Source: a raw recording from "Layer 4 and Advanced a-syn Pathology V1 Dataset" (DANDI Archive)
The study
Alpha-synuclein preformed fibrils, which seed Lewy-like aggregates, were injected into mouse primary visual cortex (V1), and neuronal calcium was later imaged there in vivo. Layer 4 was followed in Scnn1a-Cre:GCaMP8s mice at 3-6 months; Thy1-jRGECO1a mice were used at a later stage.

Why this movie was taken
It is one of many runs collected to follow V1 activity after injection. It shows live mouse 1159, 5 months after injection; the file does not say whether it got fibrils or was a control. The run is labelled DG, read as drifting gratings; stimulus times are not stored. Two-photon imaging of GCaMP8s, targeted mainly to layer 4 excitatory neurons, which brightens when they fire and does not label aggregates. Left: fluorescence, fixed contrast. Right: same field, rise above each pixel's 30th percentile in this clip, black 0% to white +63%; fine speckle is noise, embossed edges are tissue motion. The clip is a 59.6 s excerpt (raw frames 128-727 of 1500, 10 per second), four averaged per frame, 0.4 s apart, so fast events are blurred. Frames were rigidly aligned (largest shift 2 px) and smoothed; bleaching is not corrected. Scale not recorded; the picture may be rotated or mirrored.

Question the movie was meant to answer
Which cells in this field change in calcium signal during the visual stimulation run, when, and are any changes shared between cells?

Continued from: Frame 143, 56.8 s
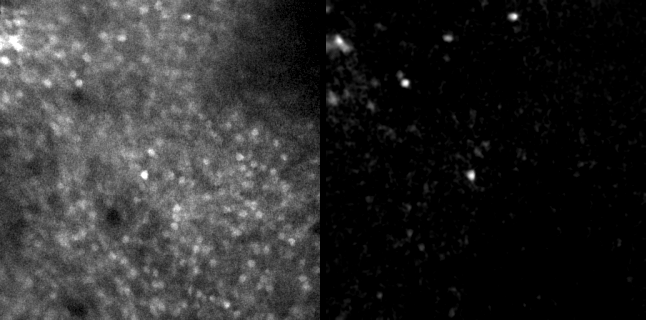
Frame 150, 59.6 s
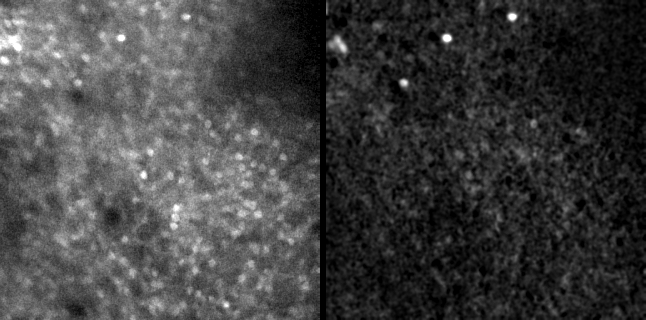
The network hands activity from one neuron to another while others keep firing. The lower central cell fades from 57.2 s and is nearly lost by 59.6 s, probably as spiking slows and calcium clears. Its last fading comes as the neuropil recovers, so loss of light cannot explain it. A neuron between the upper-left and top cells instead climbs from a modest signal at 56.8-57.2 s to an intense one by 58.0 s and holds it, probably by repeated spiking. Its rise begins in a dark field, which favours real recruitment. The top cell stays bright and the upper-left neuron weakens only slightly, so no single drive switches all four.

The neuropil lifts weakly from 58.4 s, then by about 10% field-wide at 59.6 s, shadowed corner included, again 4 s after its previous rise at 55.6-56.0 s.

Across the clip, somatic activity is sparse and mostly staggered, but the neuropil and a minority of cells, such as the right-edge cell, share a rhythm of about 4 s. A repeating stimulus is the likeliest source. Without stimulus times this cannot be assigned to a grating, and with the treatment unknown, no fibril effect can be established.

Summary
Layer 4 excitatory neurons in V1 receive visual input from the thalamus and relay it locally. When they spike, calcium enters and GCaMP8s brightens, then fades as calcium is cleared.

Here somatic activity stays sparse and keeps changing hands. A central cell leads at 0.0 s, and a cell below centre probably fires repeatedly from 3.6 to 10.4 s and again at 26.8-28.8 s. The top neuron stays active from about 10 to 26 s. The lower of two central neighbours is strong at 20.8-23.6 s and again from 51.2 s. Partly different subsets follow at 25.2, 30.0 and 36.0-36.4 s, and a cell below the shadowed corner remains bright from 38.8 to 44.0 s. At 59.6 s three upper neurons are intense while most others are quiet.

Beneath this turnover runs a rhythm of about 4 s. The neuropil swells at 4, 8, 12, 15.6, 24, 31.6, 35.6 and 40 s, and a right-edge cell flashes near 0.8, 4.4, 8.4, 16.4, 28.4, 32.4 and 36 s. Tissue drift within the aligned clip is mostly under half a pixel and the cells stay sharp through the large neuropil swings, so focus explains little except in the first 2 s and perhaps near 25 s. The field also dims by about 10% over the clip, probably by bleaching, which makes later neuropil look darker.

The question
Largely answered for which cells and when: the cell below centre is bright at 7.6 s, the top neuron and others at 16.8 s, a scattered weaker set at 36.4 s, and three upper neurons at 59.6 s. Most onsets are staggered, yet some changes are shared. Between about one in six and one in five active sites, and the neuropil, follow a 4.0 s rhythm beyond chance, with different cells peaking at different points in the cycle. Two of three other grating-labelled runs, one from this mouse, also contain cells locked to 4.0 s; this mouse's spontaneous run a month later has none. A repeated grating cycle is therefore the likely cause; 2 s blank plus 2 s grating is one published design (PMC10060165). Screen light or brightness could add to the neuropil swings, which reach the shadowed corner, but not to single-cell flashes above their surroundings.

Without stimulus times, no response can be assigned to a particular grating, and most of the longer bouts do not follow the rhythm, so they may be tuned to certain directions or spontaneous. With one animal of unknown treatment, the movie says nothing about fibril effects.

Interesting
1. The top neuron's long active period, about 10-26 s, recurs from 52.8 s at the same site. It spans several 4 s cycles, so behavioural state or disturbed calcium handling could explain it as well as strong tuning. In another fibril-seeding model, layer 2/3 somatosensory neurons became more active and more synchronous (PMC8643497), but treatment is unknown here. I am fairly sure of the persistence, not of the cause. Aligning it to stimuli, running and pupil size, with cell-attached recording, would test this.

2. The two central neighbours often act out of step: the upper is active from 4.4 s, and around 20.8-23.6 s the lower is bright as the upper fades. Mixed tuning among neighbours, known in rodent V1 (PMC5078743), could explain it. I am fairly sure they differ. Measuring both tuning curves after neuropil subtraction would test this.

3. The right-edge cell flashes at most, but not all, steps of the 4 s rhythm and with varying size. If the rhythm is the stimulus cycle, the cell may respond to most directions but unequally. I am fairly sure of the rhythm and only moderately sure it is visual. Averaging its signal over the logged stimulus times, by direction, would test this.

